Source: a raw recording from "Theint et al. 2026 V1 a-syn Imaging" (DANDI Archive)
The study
Lewy body dementias involve alpha-synuclein aggregates in cortical neurons and impaired visual perception. Thy1-jRGECO1a mice were injected in primary visual cortex (V1) with alpha-synuclein pre-formed fibrils, which seed aggregates, or a control solution, then imaged awake through a cranial window over the following months. The authors ask how the pathology affects spontaneous and visually evoked neuronal activity.

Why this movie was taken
It is one of many recordings, made to sample activity without a visual stimulus. The awake, head-fixed mouse faces a black screen 4 months after injection; the file does not say which injection it got. Two-photon imaging, upper layers of V1. jRGECO1a, a red calcium indicator, brightens in neurons and their processes when they fire; it does not report aggregates. Left: fluorescence, fixed contrast. Right: same field, rise above each pixel's 30th percentile in this clip (dF/F, 0 to +60%, smoothed); faint flickering grain is photon noise. Pixels 1.1 µm. The clip is an excerpt, 0 to 59.6 s, 150 frames 0.4 s apart, each averaging 4 raw frames taken at 10 Hz, so fast events are blurred. Frames are rigidly aligned; motion in depth and bleaching are uncorrected. The clip was not chosen for its content.

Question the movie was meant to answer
What spontaneous calcium activity, if any, occurs in this field, where and when, and in cell bodies, processes or diffusely?

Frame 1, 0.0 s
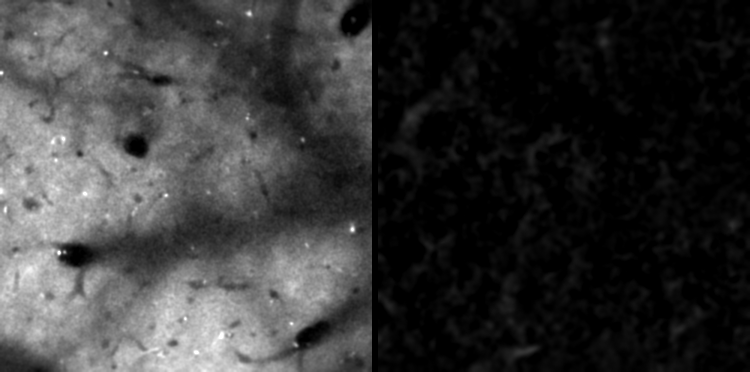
This is the neuropil of upper V1 in an awake mouse, probably layer 1 or its border with layer 2: jRGECO1a gives a fine, nearly continuous haze of dendrites and axons, with only a few small rings that are probably somata whose nuclei exclude the indicator. Much of that haze is likely the apical tufts of deeper pyramidal neurons, which Thy1-jRGECO1a lines typically label more strongly in layer 5 than in layer 2/3 (PMC6181368), mixed with local and long-range axons. Blood excludes the indicator, so larger vessels appear as black profiles and capillaries as thin dark branches, while the broad dim bands are probably shadows of surface vessels. Some small dark spots may be unlabelled glia or interneurons. The scattered bright specks could be lysosomal indicator, which is known to accumulate and not to respond to calcium (PMC4846379), bright processes or autofluorescent material; they cannot be read as alpha-synuclein aggregates.

When neurons spike or dendrites receive strong input, calcium enters, binds jRGECO1a and brightens it, then is pumped out over hundreds of milliseconds. Without a patterned stimulus, the recording tests what internally generated and state-dependent input drives, and whether it reaches single processes or the whole network.

At this moment the tissue is near baseline. The dF/F map holds weak grain and faint patches, a compact spot on a small cell in the dim upper part of the field, and a short streak near a vessel at the lower edge, which could be an active process or slight tissue movement.

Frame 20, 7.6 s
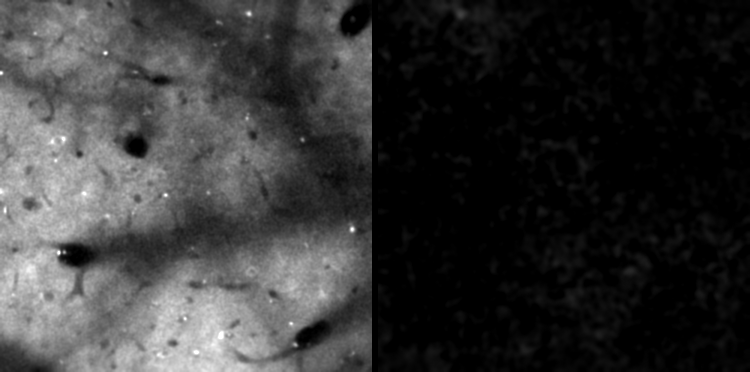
Single cells carry the clearest activity here, out of step with each other. A small compact cell in the dim upper field and a ring-shaped soma below the broad vessel shadow both brighten at 0.4 s. Then a ring about 14 µm across, at the shadow's lower edge toward the right, appears at 2.4 s, peaks at 2.8 s about 40% above its surroundings, decays by 3.6 s, rises again at 4.0 s and is gone by about 4.8 s. That ring shape, with its dim centre, fits a neuronal soma whose nucleus excludes the indicator, and the fast rise with slower decay fits two short spike bursts. A bright speck just below it stays steady, which argues against a focus change.

The neuropil fluctuates by about 3%. At 6.4-7.2 s it splits: the upper-left quarter rises, peaking near 8% at 6.8 s, while the lower right falls about 6% below baseline at 6.4 s. Opposite changes across the field would fit the brain briefly tilting in depth, probably as the mouse moved. Yet several small sites and a short process light up by 20-30% within the raised region at 6.8 s, while its branched capillary keeps its form, so local dendritic and somatic activity may be mixed in. All of it has nearly subsided by 7.6 s.

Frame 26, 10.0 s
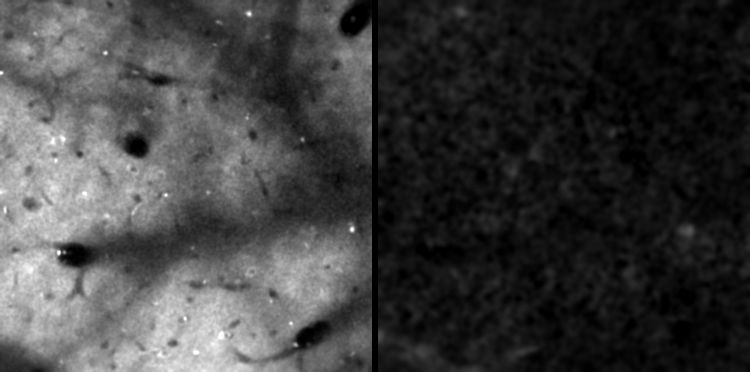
The neuropil begins to brighten together at the end of this interval. It stays near or below baseline, with only passing weak patches, through 9.2 s. At 9.6 and 10.0 s dF/F then rises by about 2.5 and 4% across nearly the whole field, with no front that can be followed. Because the change has the same sign on both sides, it differs from the split pattern at 6.4 s. It would fit many dendrites and axons receiving shared input, such as an arousal- or movement-related drive; stimulus-independent neuropil fluctuations in V1 are known to be coherent over at least 200 µm (PMC5519560). A small uniform shift in depth could look similar, and two frames cannot separate the two.

The ring-shaped soma at the right-hand edge of the vessel shadow, active at 2.8-4.0 s, lights up again at 10.0 s, about 20% above its surroundings; its recurrence fits intermittent bursting. The ring below the shadow flickers faintly at 8.4 s. The streak by the lower vessel also returns, faintly at 8.4 s and again at 10.0 s; its recurrence at a vessel leaves movement a real possibility.

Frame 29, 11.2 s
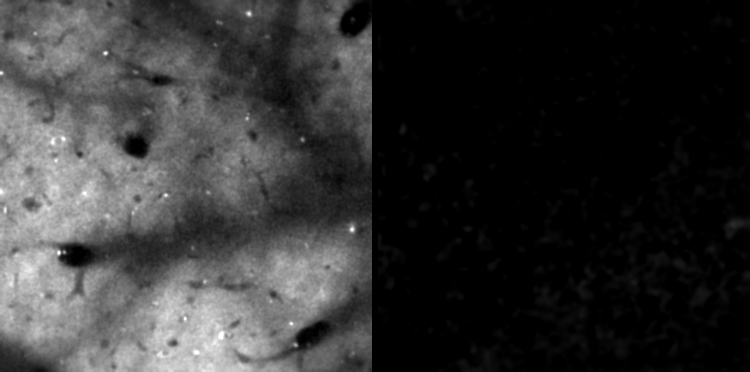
The shared neuropil rise is over within about a second. It persists at 10.4 s, fades at 10.8 s, and by 11.2 s most of the field is slightly below baseline, with a weak remnant toward the lower right. The decline is fast enough for calcium clearance after a brief shared input. Dipping below baseline is not evidence against this: the baseline is each pixel's 30th percentile, so ongoing synaptic activity normally carries the neuropil both above and below it. The uneven drop leaves a small shift in depth possible, and less drive or dilating vessels above could also dim the signal.

The ring-shaped soma beside the vessel shadow stays bright at 10.4 s, about 23% above its surroundings, is weak at 10.8 s and gone at 11.2 s. That decay outlasts the peak of the neuropil rise and would suit calcium clearing after a short burst. A separate spot at 11.2 s lies nearer the right edge, close to a bright speck that changes shape slightly, so displacement could produce it.

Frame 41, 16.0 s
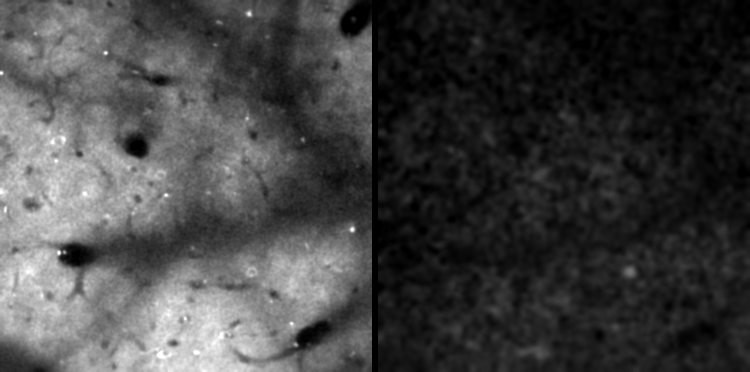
Individual cell bodies brighten in turn, and the neuropil ends in its strongest shared rise so far. A ring-shaped cell left of the round central vessel jumps at 12.0 s, about 20% above its surroundings, then decays to half by 12.4 s and stays faintly raised to about 13.6 s, as expected for a spike burst followed by calcium clearance. The soma at the right-hand shadow edge fires again, probably, at 12.4-12.8 s. At 14.8 s two small cells just below the round vessel light up together while the upper-left neuropil is slightly raised. A ring about 12 µm across below the vessel shadow brightens at 15.6 s and stays bright at 16.0 s; its dim centre marks it as a soma. These cells brighten at different times, so they do not simply follow one movement.

The neuropil rises weakly at 12.0-12.4 s, drops at 12.8 s and is below baseline at 13.6 s. At 14.4 s a faint patch lights up above the broad vessel shadow. By 16.0 s dendrites and axons have risen together by about 6%, 8% toward the lower right. This repeated waxing would fit common state-dependent input; thin capillaries do not sharpen with it, although a small depth shift cannot be excluded.

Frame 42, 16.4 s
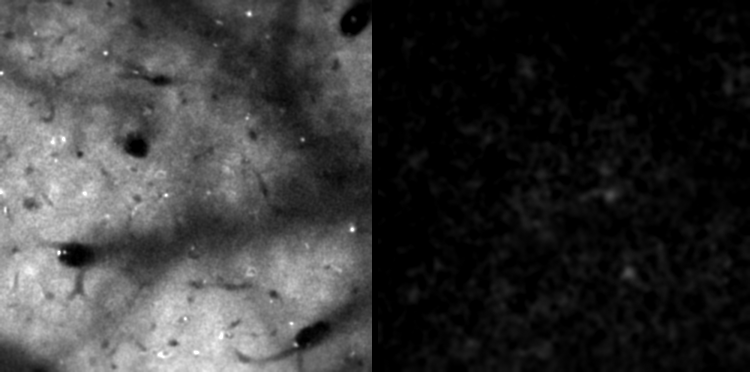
The shared neuropil rise collapses within one frame, from about 6% to under 1%, while two local sites stand out. Such a fall is fast for jRGECO1a, whose half-decay in V1 is about 0.4 s (PMC4846379), but it is within what calcium does here: in a grating recording of nearly the same field in this mouse, rises locked to the stimulus cycle averaged about 6% and also vanished within one frame. The speed therefore does not point to movement, and a brief shared synaptic input explains it, with a depth shift still possible.

The ring-shaped soma below the vessel shadow keeps its signal for a third frame, only slightly dimmer, while its surroundings darken. This decoupling favours calcium in that cell, as after a short burst of spikes; its nucleus was already outlined before it brightened, so it did not need to move into focus.

A second site appears above the broad vessel shadow: a compact patch with a faint tail, roughly 40-50 µm in all. The shape would fit a soma or dendritic branch point with an active process, but one frame leaves that tentative.

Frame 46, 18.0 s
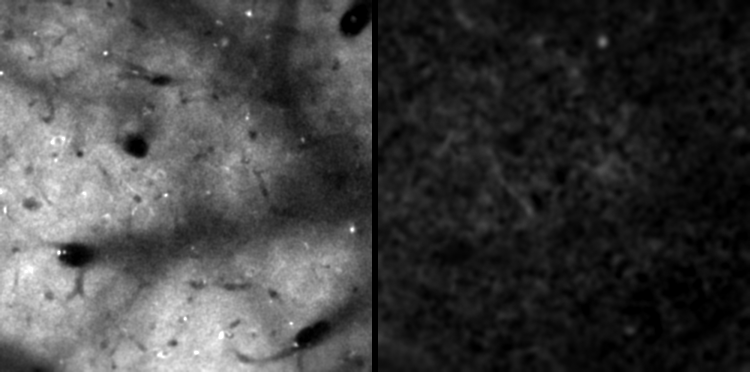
The neuropil drops below baseline, then brightens again by about 5% across most of the field. The sites lit at 16.4 s are essentially lost at 16.8 s, as the whole tissue dims; the ring-shaped soma's event thus lasted about a second from its start at 15.6 s. At 17.6 s the rise favours the left half while the lower right stays dark; by 18.0 s it has spread there too. A staggered input could do this, and a tilt in depth could also contribute.

The strongest local event is the small compact cell in the dim upper field, about 8 µm across, which jumps at 18.0 s to some 40% above its surroundings. A bright speck about 12 µm away does not change, so a focus shift is an unlikely cause and calcium entry during firing is the better reading. A compact patch above the vessel shadow at 17.6 s is gone by 18.0 s.

Fine structure emerges within the rise: a straight process roughly 90 µm long, probably a dendrite or axon, stands out beside and below the round central vessel, with a shorter one nearby. Either could be carrying calcium or sliding into focus.

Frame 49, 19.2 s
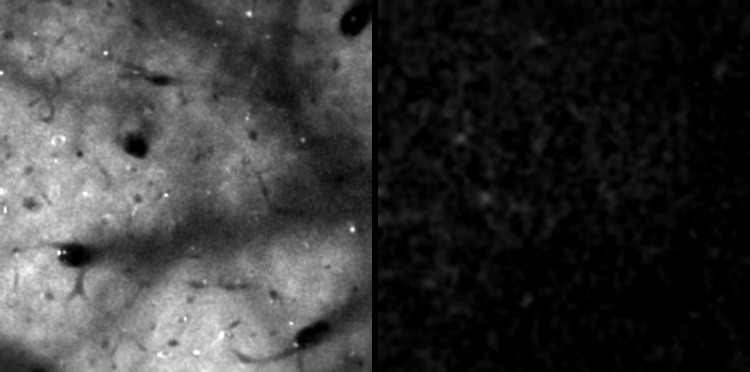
The shared neuropil rise halves within a frame, with a faint patch above the broad vessel shadow among the brighter remnants at 18.4 s. By 18.8 s the lower right is darkest, slightly below baseline, while the upper left is raised by about 4%. Tilting in depth could give this pattern, and so could input that reaches one part of the neuropil more than another.

The straight process fades more slowly than its surroundings, still standing out at 18.4 s, shortened at 18.8 s and gone by 19.2 s. That decay would suit calcium clearing from a dendrite or axon, but an oblique process leaving a tilted plane would also shorten.

Cells take turns. The upper cell is dark again by 18.4 s, just as the ring-shaped soma below the vessel shadow, active at 15.6-16.4 s, brightens once more for one frame. At 18.8 s a compact site about 10 µm across, beside the fading process, rises some 25% above its surroundings and is about half as strong at 19.2 s. That rise and decay against dimming tissue would fit a small cell or dendrite firing briefly, and these asynchronous signals together fit sparse firing better than one common movement.

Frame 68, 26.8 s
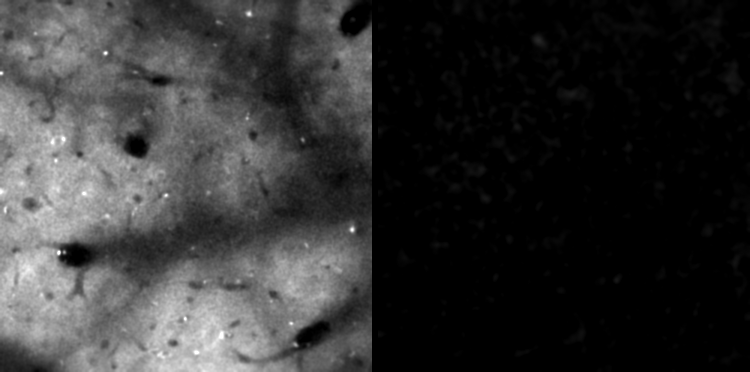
Cells keep lighting up briefly and separately while the neuropil drifts a few percent around baseline, with no lasting or spreading activation. The soma at the right-hand shadow edge brightens at 22.4 s, the small upper cell at 23.6 s, and at 26.0 s both another upper cell, above the upper vessel, and the ring-shaped soma below the shadow. The cell above the upper vessel reaches about 20% over its surroundings at 26.0 s and is still faintly lit at 26.8 s as the tissue dims. A site at the right edge rises at 24.8-25.6 s and is gone by 26.8 s. Recurrence at the same somata would fit intermittent spike bursts.

The neuropil is slightly below baseline at 20.4 s and raised by about 3% almost everywhere at 21.6 s. From 23.2 to 26.4 s a weak rise is mainly toward the lower right while the upper left dims, and at 26.8 s both are low. Regional synaptic input could vary like this, as could slow brain movement through the focal plane.

The straight process and its shorter neighbour reappear at 25.6 s without a field-wide rise. The lower-edge streak also returns when its surroundings are dim, at 20.4 and 24.4 s, which leaves movement likely there.

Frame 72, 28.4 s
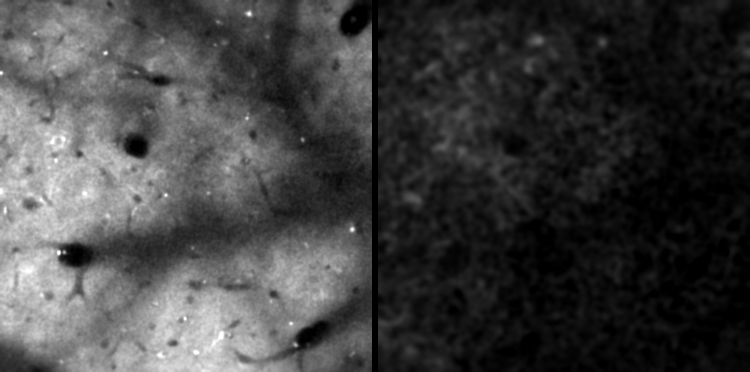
The neuropil climbs from below baseline to a broad, modest activation, and this rise builds over about a second instead of jumping within a frame. At 27.2 s only faint grain survives in the upper left; by 27.6 s the left side leads, by 28.0 s most of the field except the lower right has joined, and at 28.4 s the field averages about 5% and the upper-left quarter 9%. A ramp like this would fit growing shared input to dendrites and axons, as in an arousal change. The tilt resembles 17.6 s, so depth movement may contribute, but capillary contrast does not change with the rise.

Two upper cells brighten together at 28.4 s: the small one in the dim upper field, about 20% above its surroundings, and the one above the upper vessel. Both have lit before at separate times, so they may share this input while also firing independently. A compact spot at the left, already faint at 28.0 s, adjoins a dark, unlabelled profile, so displacement could mimic firing there.

The straight process is only faintly visible at 28.4 s. At 25.6 s it was clearer with little neuropil rise, so it does not simply follow this tilt.

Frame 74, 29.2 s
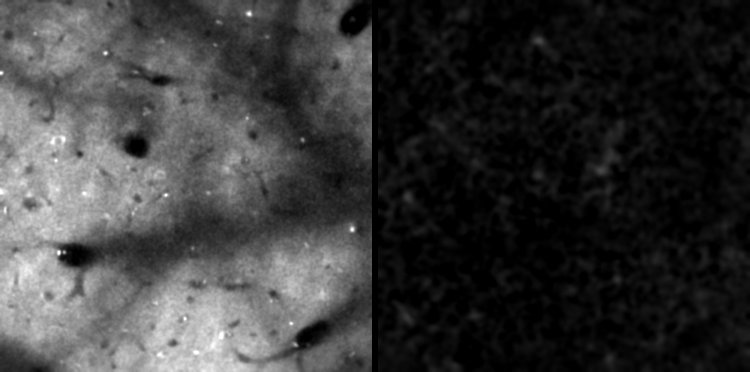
The neuropil begins to relax from its shared rise: the average falls from about 5 to 3% at 28.8 s and 2% at 29.2 s, so most tissue is still slightly above baseline. This stepwise decline would fit calcium clearance after brief input. The thin capillary toward the right looks a little shorter at 29.2 s, but it flickers as much in quiet frames, so it is weak evidence for a returning focal plane.

Local sites separate from this decline. The cell above the upper vessel stays lit through 28.8 and 29.2 s, about 15% above its surroundings, while the small cell in the dim upper field has already gone dark; neighbours that brightened together thus decay apart, which favours separate calcium signals. A patch with an upward extension above the broad vessel shadow appears at 28.8 s and persists at 29.2 s, roughly where the 16.4 s patch lay. Recurrence against dimming tissue would suit a neuron or dendrite firing intermittently, though it could also be a structure repeatedly entering focus. A weaker spot beside the round vessel coincides with a small ring, probably a soma, and the left spot lingers but shrinks.

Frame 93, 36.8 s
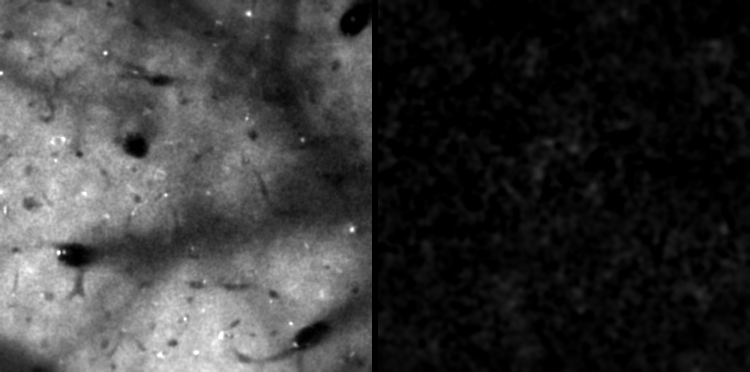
Two somata that have fired before, probably, give the main events of this stretch, while the network shows no lasting or spreading activation. The ring-shaped soma below the vessel shadow stands out at 30.4 s, about 20% above its surroundings, and fades over the next second. The larger ring at the shadow's right-hand lower edge jumps at 34.8 s to about 30% above its surroundings, holds at 35.2 s, weakens at 35.6 s and is nearly gone by 36.4 s. A rise within one frame, sustained for about a second and then decaying, is what a spike train and calcium clearance would give; this is the same soma that lit at 2.8, 10.0, 12.8 and 22.4 s.

The neuropil dips and recovers. At 31.6 s it is below baseline; toward the lower right it is weakly raised at 32.8 s; at 33.2 s the whole field rises by about 3% for a single frame; by 35.6 s a slight rise favours the centre and upper left. Slow depth movement or regional input could both contribute. The straight process and its shorter neighbour return at 34.8-35.6 s, when the neuropil is only slightly raised, so they need not depend on a shared rise. The right-edge spot recurs at 30.4, 32.8 and, faintly, 36.8 s beside a bright speck, so displacement is likely there.

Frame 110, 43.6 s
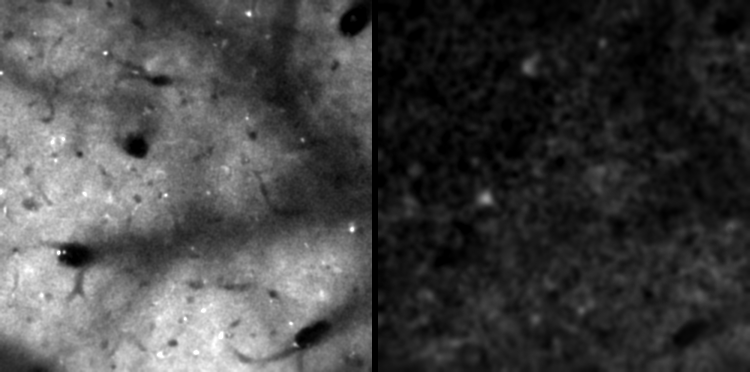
The neuropil ends the interval in its strongest shared rise so far, while the tissue has probably also shifted in depth. Before that it keeps wavering: raised by about 4% almost everywhere at 39.2 s, weakly toward the left at 41.2 s, then mainly toward the lower right at 42.4 s. It climbs through 43.2 s to about 7% at 43.6 s, 10% toward the lower right, as growing shared input could produce. However, new thin capillaries appear near the round vessel, the right-hand one lengthens, and the small ring and straight process beside that vessel become indistinct, so a different depth is probably in view.

Cells are active along the way. The small ring just below the round vessel brightens at 38.8 s, and the small upper cell at 42.0 s, about 25% above its surroundings in otherwise quiet tissue, then again at 43.6 s. At 43.6 s the compact site below and left of the round vessel that was active at 18.8 s lights up by nearly 30%, which fits the same cell or dendrite firing again. The crescent above the upper vessel, faint at 38.0, 40.0 and 42.4 s and clearer at 42.0 s, is also bright; its place at a vessel edge leaves refocusing likely. From 42.8 s an oblique streak beside the right-hand shadow, probably a dendrite or axon, stands out.

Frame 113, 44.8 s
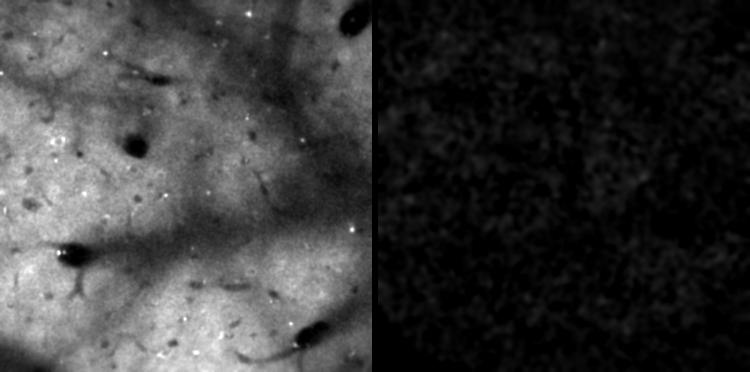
The shared neuropil rise peaks and then largely subsides within about 0.8 s. Dendrites and axons brighten further to about 10% at 44.0 s, 14% toward the lower right, the largest rise so far, while vessel interiors stay dark; they fall to about 5% at 44.4 s and 1-2% above baseline at 44.8 s. This stepwise decline fits calcium clearance after a strong common input: about half of the signal is lost per frame, close to the indicator's own decay of some 0.4 s (PMC4846379). The thin capillary toward the right stays long and distinct as the signal collapses, so the fall does not simply reverse the proposed depth shift. Shared calcium is therefore the better explanation of this rise and fall, perhaps on top of a change in depth that remains.

The oblique streak beside the right-hand shadow is brightest within this rise and fades with the neuropil, as a dendrite or axon sharing the input might. The compact site below the round vessel and the crescent from 43.6 s are lost by 44.0 s. The small upper cell instead stays lit at 44.0 s and strengthens at 44.4 s, about 30% above its surroundings, as the neuropil falls, and the soma below the vessel shadow, seen at 30.4 s, stands out again at 44.4 s. That independence favours their own firing.

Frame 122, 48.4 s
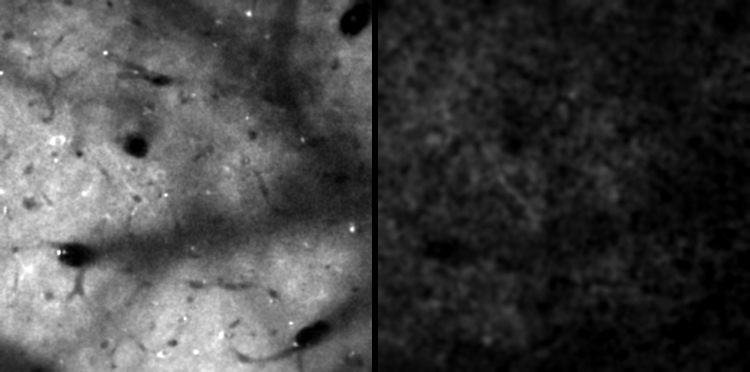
One probable neuron stands out between two neuropil rises. The neuropil first rebounds by about 4% at 45.2 s. Then a small ring just below the round vessel, as expected for a soma with a nucleus that excludes jRGECO1a, lights up faintly at 45.6 s, peaks at 46.0 s, about 20% above its surroundings, and is weak at 46.4 s. This rise and decay would fit calcium entering during a short spike burst and being cleared. Its dark nucleus was already outlined at 45.2 s, so it did not have to enter focus. It is the cell that brightened at 14.8 and 38.8 s. The small upper cell fires again, probably, at 47.6 s, about 25% above its surroundings; spots above the upper vessel and at the left are briefer or weaker.

After a lull at about 46.8 s, dendrites and axons brighten at 48.0 s and more by 48.4 s, when the field averages 6% and the upper-left quarter 9%, with the lower right least affected. The straight process reappears from 47.6 s, before the rise is strong, and stays through 48.4 s. As it has appeared both with and without shared rises, its return does not by itself show that the tissue moved; a calcium signal in one neurite or a small refocus could each explain it.

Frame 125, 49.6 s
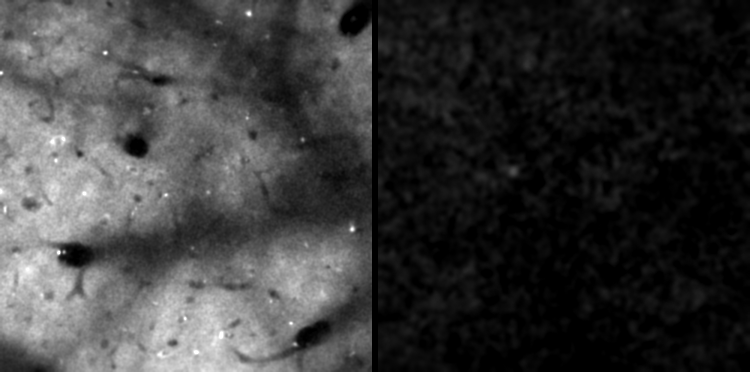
The probable neuron just below the round vessel brightens again as the neuropil around it slowly settles. Its small ring stands out most at 48.8 s, about 18% above its surroundings, dips at 49.2 s and brightens again slightly at 49.6 s. A sharp rise, a partial decay and a second rise would fit repeated short spike bursts with calcium clearing from the soma between them, about 3 s after its 46.0 s event. The ring and its nucleus are visible before each event, so firing is the better explanation, though a small change of focus cannot be excluded.

The neuropil declines gradually, from 6% at 48.4 s to about 2% at 49.6 s, and the upper left stays highest while the lower right is near baseline. This outlasts the collapses at 16.4 and 44.4 s, so the shared input probably tapers instead of ending abruptly; a lasting tilt in depth could also hold the upper left bright. The straight process is largely lost from dF/F within one frame, just as the ring brightens, so either one neurite falls silent or the plane shifts slightly. A patch above the upper vessel returns at 49.2 s and is fading by 49.6 s, at a vessel edge where refocusing remains likely.

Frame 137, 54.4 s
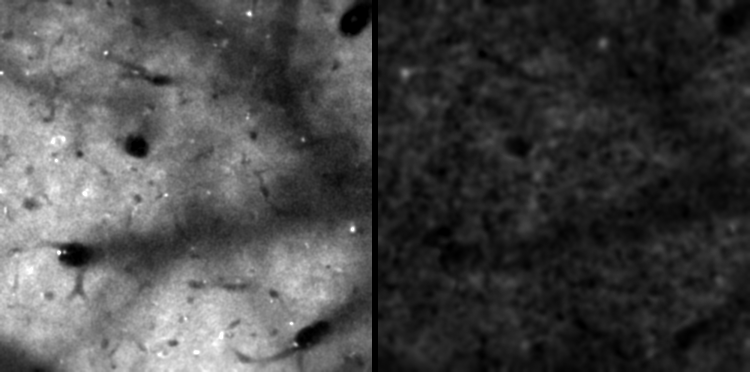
Several cells fire separately, probably, before the neuropil ends this stretch in its second-strongest shared rise. The ring-shaped soma below the round vessel brightens once more at 50.0 s, about 20% above its surroundings, and is quiet by 50.8 s. The small upper cell gives its strongest event at 52.0 s, about 40-50% above its surroundings in quiet tissue, and is still bright at 52.4 s before darkening by 52.8 s; a bright speck beside it does not change, so calcium entry during a burst is more likely than refocusing. The soma at the right-hand shadow edge follows at 53.6 s. At 54.4 s the upper cell lights again, with a new spot at upper left.

The neuropil hovers slightly above baseline at 50.4 and 52.0 s, rises by about 4% at 52.8 s, strongest on the right, favours the upper half at 53.6 s, and reaches about 8% across the whole field at 54.4 s. The round vessel and parts of others stay dark within this rise, so it belongs to the labelled tissue, as shared synaptic input would produce. A curved capillary at upper left looks shorter in places, so a small depth shift may contribute, but none is needed to explain a rise of this size and speed.

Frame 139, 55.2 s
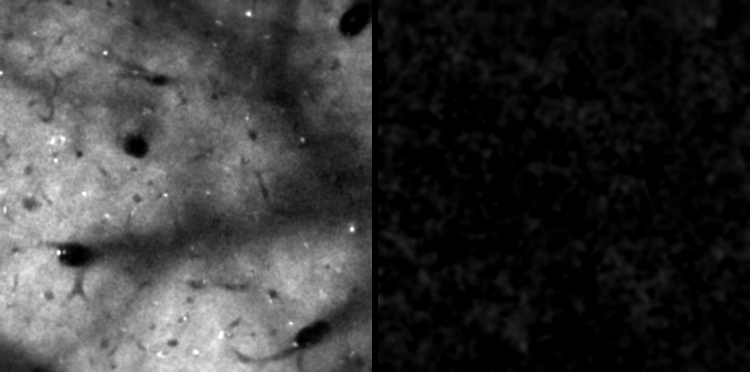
A small cell or dendrite inside the right-hand vessel shadow gives the largest single-site signal of the recording so far as the shared neuropil rise drains away. It is dark at 54.4 s, jumps at 54.8 s to more than 50% above its surroundings, and falls to about a third of that at 55.2 s. The compact site, about 8 µm across, rises within one frame and decays without vanishing, as calcium does after a spike burst in a cell body or a strong dendritic event. With one event, entry into focus is not wholly excluded.

Dendrites and axons are already dimmer at 54.8 s, at about 5%, and by 55.2 s the field is back within 1-2% of baseline. This stepwise, nearly field-wide decline would fit calcium clearance after a brief common input. The curved capillary at upper left looks longer as the signal falls, and a short capillary segment emerges below and left of the round vessel, so some movement in depth may accompany it.

Other local signals are brief. The upper-left spot is largely gone by 54.8 s and the small upper cell is fading. The small streak at the lower edge returns weakly and lingers faintly at 55.2 s, still with no clear sign of being an active process.

